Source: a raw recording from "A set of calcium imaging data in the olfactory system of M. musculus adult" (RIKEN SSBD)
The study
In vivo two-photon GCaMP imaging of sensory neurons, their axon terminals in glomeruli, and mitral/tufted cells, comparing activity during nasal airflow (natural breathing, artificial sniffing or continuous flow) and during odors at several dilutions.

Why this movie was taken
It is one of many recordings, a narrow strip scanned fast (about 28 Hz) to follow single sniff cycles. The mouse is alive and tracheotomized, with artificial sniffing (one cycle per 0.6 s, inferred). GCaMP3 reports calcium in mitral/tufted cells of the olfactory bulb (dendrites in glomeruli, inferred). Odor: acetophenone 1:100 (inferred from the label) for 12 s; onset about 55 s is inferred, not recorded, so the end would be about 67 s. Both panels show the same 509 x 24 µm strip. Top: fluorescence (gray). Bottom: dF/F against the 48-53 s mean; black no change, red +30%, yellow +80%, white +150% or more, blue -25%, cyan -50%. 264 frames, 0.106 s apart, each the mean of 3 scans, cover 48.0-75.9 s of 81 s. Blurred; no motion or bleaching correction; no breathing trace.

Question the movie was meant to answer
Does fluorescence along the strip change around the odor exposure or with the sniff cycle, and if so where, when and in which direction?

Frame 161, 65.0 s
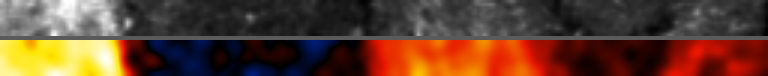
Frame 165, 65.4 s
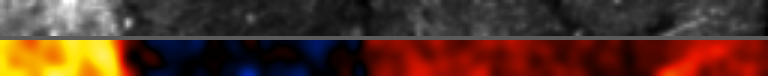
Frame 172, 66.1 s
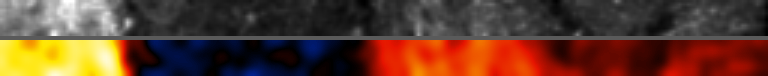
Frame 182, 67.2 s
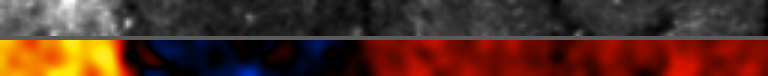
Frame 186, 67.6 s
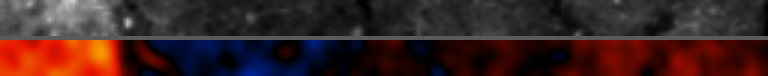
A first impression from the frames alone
One volley is missed in both main groups at odor end, then only the first glomerulus restarts. Seen: both groups peak at about 66.9 s and fail to renew near 67.5 s. By 67.8 s the first glomerulus has sunk to about +30%, well under its earlier troughs, and the second group is at or below rest. The first glomerulus then returns to about +75% at 68.0 s and cycles every 0.6 s, while the second group stays silent. The earlier summary reports the same pattern in all four trials. Inference: simple washout should shrink volleys progressively rather than remove one and then restore nearly full size. Candidates are a clean-air or flow transient when the valve switches, brief network inhibition at odor offset, or receptor neurons that need a short recovery before residual odor excites them again.

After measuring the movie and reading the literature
One odor-driven beat skipped when the odor ends
In four of four trials on one spot in a mouse's olfactory bulb, the response nearly skips the first sniff after a 12-second odor and comes back strongly on the next, while a second spot just stops; a short pulse of clean air at the valve is the likeliest cause but could not be tested.

The cause could not be tested: the movies carry no odor or airflow trace and there is no clean-air valve control. What follows is what is seen, in one glomerulus, one field and four repeated trials.

An artificially sniffed mouse received acetophenone for about 12 s. Two regions rose and fell with each 0.600 s sniff. I undid the display gamma, measured each region, and aligned the four trials on the sniff clock, where they superimpose.

In 4 of 4 trials the first glomerulus gives 20 volleys, equal to 12.0 s, and nearly fails on the next sniff. It falls to +33 to +45%, when its lowest in-odor trough was +101 to +109%. It then returns and continues. The gap between peaks is 2.10-2.15 cycles; none of 123 other intervals exceeds 1.08. Where odor began about a second later, the dip came about a second later. Motion, saturation and repeated frames do not explain it, nor can averaging three scans remove one whole volley.

Three parts of the first description need correcting. The skipped volley is cut by most of its size, with a small remainder visible in 3 of 4 trials. The return is strong, but full size depends on the assumed calcium decay: 0.91-1.00 of an in-odor volley in the fitted model, 0.45-0.99 across other decays. And the second group does not miss one volley: in 4 of 4 trials its odor response ends, leaving a weak clean-air ripple like that before odor.

The reader's argument that progressive washout cannot cut one volley and then restore a larger one holds for the first glomerulus only. It does not pick a cause. I favor delivery, a clean-air pulse at valve closure and then residual odor (about 50%): restored volleys come roughly 40-60 ms later and fade over seconds, as weaker odor might produce. Against it, the second group shows no returning odor, and the first glomerulus recovers much of its volley in one sniff; the late phase could also reflect airflow response. Gain recovery after adaptation (about 20%), offset inhibition (about 15%) and an undelivered or weakened sniff (about 10%) remain open.

The nearest paper I opened, PMC6597857, reports small post-odor transients from incomplete clearance, but in the passages read no skipped sniff followed by strong return. The probable source paper, Iwata and colleagues 2017, was not in the open collection; its Figure 5 or S5 may plot these trials. A clean-air to clean-air switch with an odor sensor at the nose, and axon-terminal imaging, would separate delivery from biology.

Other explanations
1. Recovery of receptor or glomerular gain (untested), about 20%: after 12 s of odor, residual odor falls below an adapted threshold and sensitivity returns within a sniff. For: G1-only dip and return; with short assumed decays the return grows over the next sniffs (0.45-0.64, then 0.62-0.81). Against: most of the recovery happens in 0.6 s; no input recording.
2. Brief network inhibition at odor offset (untested), about 15%. For: offset-activated juxtaglomerular neurons in mouse (PMC3578271). Against: G3 and G4 show no consistent change (each higher in the gap cycle in 3 of 4 trials, within ordinary fluctuations).
3. One artificial sniff not delivered or weakened, about 10%. For: no airflow trace; G2 and G1 drop together; in trial 1 neither group shows a clear bump. Against: a slope break at inhalation phase in 3 of 4 trials in both groups; G2's gap response is about its clean-air size in the fitted model; the clock resumes in register.
4. Imaging or analysis artefact, under 3%: see controls. 
5. Mixed or other, about 2%.

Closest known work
Nearest: PMC6597857 (opened, passages read): artificial inhalation, two-photon imaging in mouse bulb; small transients immediately after odor, attributed to incomplete clearance. Same: residual response after offset. Differs, and left as new: one strongly reduced sniff followed by strong return, in one glomerulus.
PMC6397952 (opened, passages): mitral/tufted cells signal sniff-to-sniff concentration steps, adaptation a proposed mechanism. Differs: designed steps, spikes, no one-sniff dip and return in passages read.
PMC3578271 (opened, passages): juxtaglomerular neurons active at odor offset. Differs: other cells, no sniff resolution.
PMC4672005 (opened, passages): sniff-scale change after the first odor sniff. Differs: onset, not offset.
PMC3610170 (opened, passages): apparent offset responses from altered sniffing. Differs: natural sniffing; here the period is 0.600 s.
PMC8092659 (opened, passages): receptor neurons need recovery after prolonged current. Differs: knockout mice, behavior.
PMC3761593 (odor afterimage) and PMC3098702 (rapid odor sampling) could not be opened: leads only.

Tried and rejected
Missed-then-silent volley in G2: rejected; odor response ends and the ripple remains. Complete loss of the G1 volley: not established; the fitted model needs 0.13-0.25 and omitting that cycle worsens the pooled fit error from 0.414 to 1.057, but shorter decays allow zero in trial 1. Near-full return: weakened, 0.45-0.99 across decays. Chance: 0 of 123 other peak intervals resembles the gap. Recording-time event: the dip moves with the later odor in trial 4. Disinhibition of G3/G4: not consistent. G2a (columns 150-345) as sniff monitor: gap bump of about 0.03 in some trials, too near noise. Valve locked to the sniff clock: cannot tell, since response onset follows inhalation anyway.
Processing: frames are means of 3 scans, about 5.7 per sniff; this blurs volley shape but cannot remove one whole volley in one region and cycle. The gray panel is smoothed, 8-bit, with detector offset not subtracted, so percentages are approximate. The excerpt ends at 75.9 s, so full decay is unseen. The strip is one optical plane.

